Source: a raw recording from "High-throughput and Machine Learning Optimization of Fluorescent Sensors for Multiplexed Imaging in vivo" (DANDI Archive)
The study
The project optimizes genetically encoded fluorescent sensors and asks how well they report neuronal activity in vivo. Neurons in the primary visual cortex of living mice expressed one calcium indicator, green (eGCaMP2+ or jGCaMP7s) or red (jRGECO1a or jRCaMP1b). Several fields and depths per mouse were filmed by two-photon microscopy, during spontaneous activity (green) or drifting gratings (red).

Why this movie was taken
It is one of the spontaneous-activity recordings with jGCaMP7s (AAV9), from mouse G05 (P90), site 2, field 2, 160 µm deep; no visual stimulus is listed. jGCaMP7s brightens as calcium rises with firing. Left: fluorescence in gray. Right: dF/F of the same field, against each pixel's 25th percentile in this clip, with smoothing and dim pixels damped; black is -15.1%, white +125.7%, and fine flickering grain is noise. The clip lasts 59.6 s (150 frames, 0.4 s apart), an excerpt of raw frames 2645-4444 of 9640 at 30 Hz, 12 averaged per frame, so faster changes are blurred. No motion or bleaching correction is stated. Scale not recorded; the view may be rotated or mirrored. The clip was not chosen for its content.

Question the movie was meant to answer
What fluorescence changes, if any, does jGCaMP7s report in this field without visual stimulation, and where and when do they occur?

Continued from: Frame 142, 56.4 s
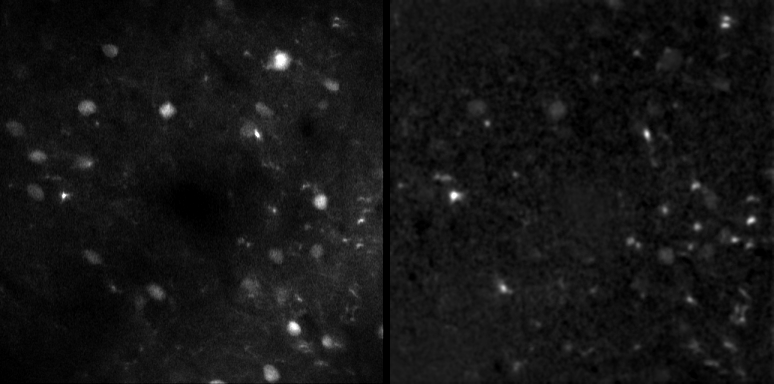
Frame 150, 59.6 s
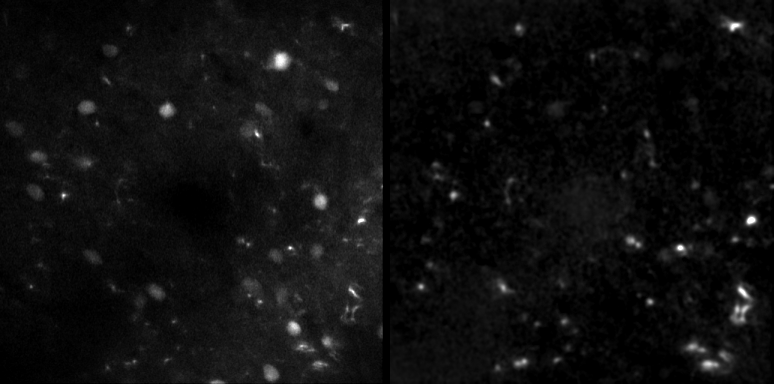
A cluster of neurites near the lower-right edge fires strongly, the clearest group event in the last seconds. Its looped strands and the one above them, faint at 56.8 s, rise together at 57.2 s and are intense by 57.6 s, holding their shape to 59.6 s. The upper strand surges again at 59.6 s, while the lower ones lose about a third of their peak. The joint rise suggests branches of one axon or thin dendrite, although the upper strand fired alone at 54.0 s, so two co-active processes also fit.

The curved process left of the vessel lights again along its arc at 58.0 s and dims by 59.6 s. An oblique process at upper left, probably the one active near 5 and 41 s, also appears at 58.0 s but fades less. Puncta along the lower edge build up, and one well below the mid-right soma and one at the upper right flare at 59.6 s, while the left-hand punctum and the right-hand chain's upper site slowly clear.

No soma shows a clear transient; several evenly filled ones lose the slow extra brightness they held from about 38 to 55 s. Over the clip, jGCaMP7s thus reports mostly staggered, recurring activity in small compartments, with occasional firing of dim or out-of-focus somata. The field-wide swings fit neuropil calcium better than movement, but their speed remains unexplained.

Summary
Neurons in upper visual cortex, probably layer 2/3, express jGCaMP7s, which brightens when calcium entering during spikes binds it and dims as the calcium is cleared. Over 59.6 s, most clear activity was in small compartments, probably axonal boutons or short neurite segments, and many fired more than once. A curved process left of the vessel lit at 0–1.2 s, at 8.0–8.4 s, weakly at 16.4 s and again at 58.0 s. A lower-right punctum stayed high from 10.8 to about 26 s, and left-side neurites rose together at 16.4–17.2 s. A chain right of the vessel, whose upper site fired from 18.4 s, was sustained from 26.4 s, strongest at 34–38 s, and strengthened again near 43.2, 47.2 and 54.8–55.6 s. A row beyond the mid-right soma was active around 41–45 s and recharged near 47 s. One soma fired at 46.8 s and fell to half in about 2.4 s; a neighbour rose at 49.2 s and again near 53.2 s. Soft soma-sized patches rose near 5, 22, 45, 51 and 53.6 s. Lower-right neurites fired strongly from 57.2 s. Neuropil signal swung repeatedly, and most filled somata were slowly brighter by 13–28% near 40 s than near 20 s.

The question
The movie answers this partly. Without a listed stimulus, jGCaMP7s does report local changes: staggered, recurring brightening of compact puncta and processes across the field, especially right of the vessel (0.0, 15.6, 43.6 and 59.6 s). Clear transients of in-focus somata are rare, confined to one dim cell at 46.8 s and a dim neighbour at 49.2 and 53.2 s; a few other dim or out-of-focus cells probably fired too. Bright, evenly filled somata show only slow changes. Sites lighting separately, with neighbouring somata stable and the tissue holding its lateral position, argue for real firing. The field-wide swings (44.4–46.0 s, for example) add about as much signal over somata as beside them and leave somata nearly unchanged above their surroundings, so neuropil calcium is likelier than movement, focus or illumination. The vessel is too dark here to test for stray light. The movie cannot show spike counts, or whether the puncta are axonal or dendritic, or whether the slow somatic gain is calcium or axial drift.

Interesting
1. The neuropil signal falls by as much as 10% dF/F in 0.4 s, about as abruptly as it rises, whereas isolated puncta here take 2–3 s to lose half their gain. Coherent neuropil activity over at least 200 µm is known in mouse visual cortex [PMC5519560] and is the likeliest source, but the fast falls sit badly with a slow sensor. Confidence is moderate for neuropil, low for the cause of the speed. Full-rate frames, a vessel or shutter-closed light reading, a calcium-insensitive marker and a local field potential would test this.

2. The neurons with clear transients were dim, one of them ring-shaped, whereas bright, evenly filled somata gave none. Nuclear filling may mark overexpression that blunts responses: with GCaMP6m in mouse cortex, nucleus-filled neurons responded less [PMC9699699]. Confidence is low with two responders. Comparing nuclear-to-cytoplasmic ratio with transient rate over many cells, or with targeted recordings, would test it.

3. Some puncta stay raised for 5–15 s. One bouton-like site that fired at 23.2 and 50.8 s, with nearly equal peaks, halved in about 3 s each time, so longer plateaus probably need repeated spiking, and the right-hand chain's stepwise gains support that. Slow local calcium clearance remains possible; confidence is moderate. Faster imaging, a faster indicator and local spike block with tetrodotoxin would separate them, and sparse labelling would identify the compartments.

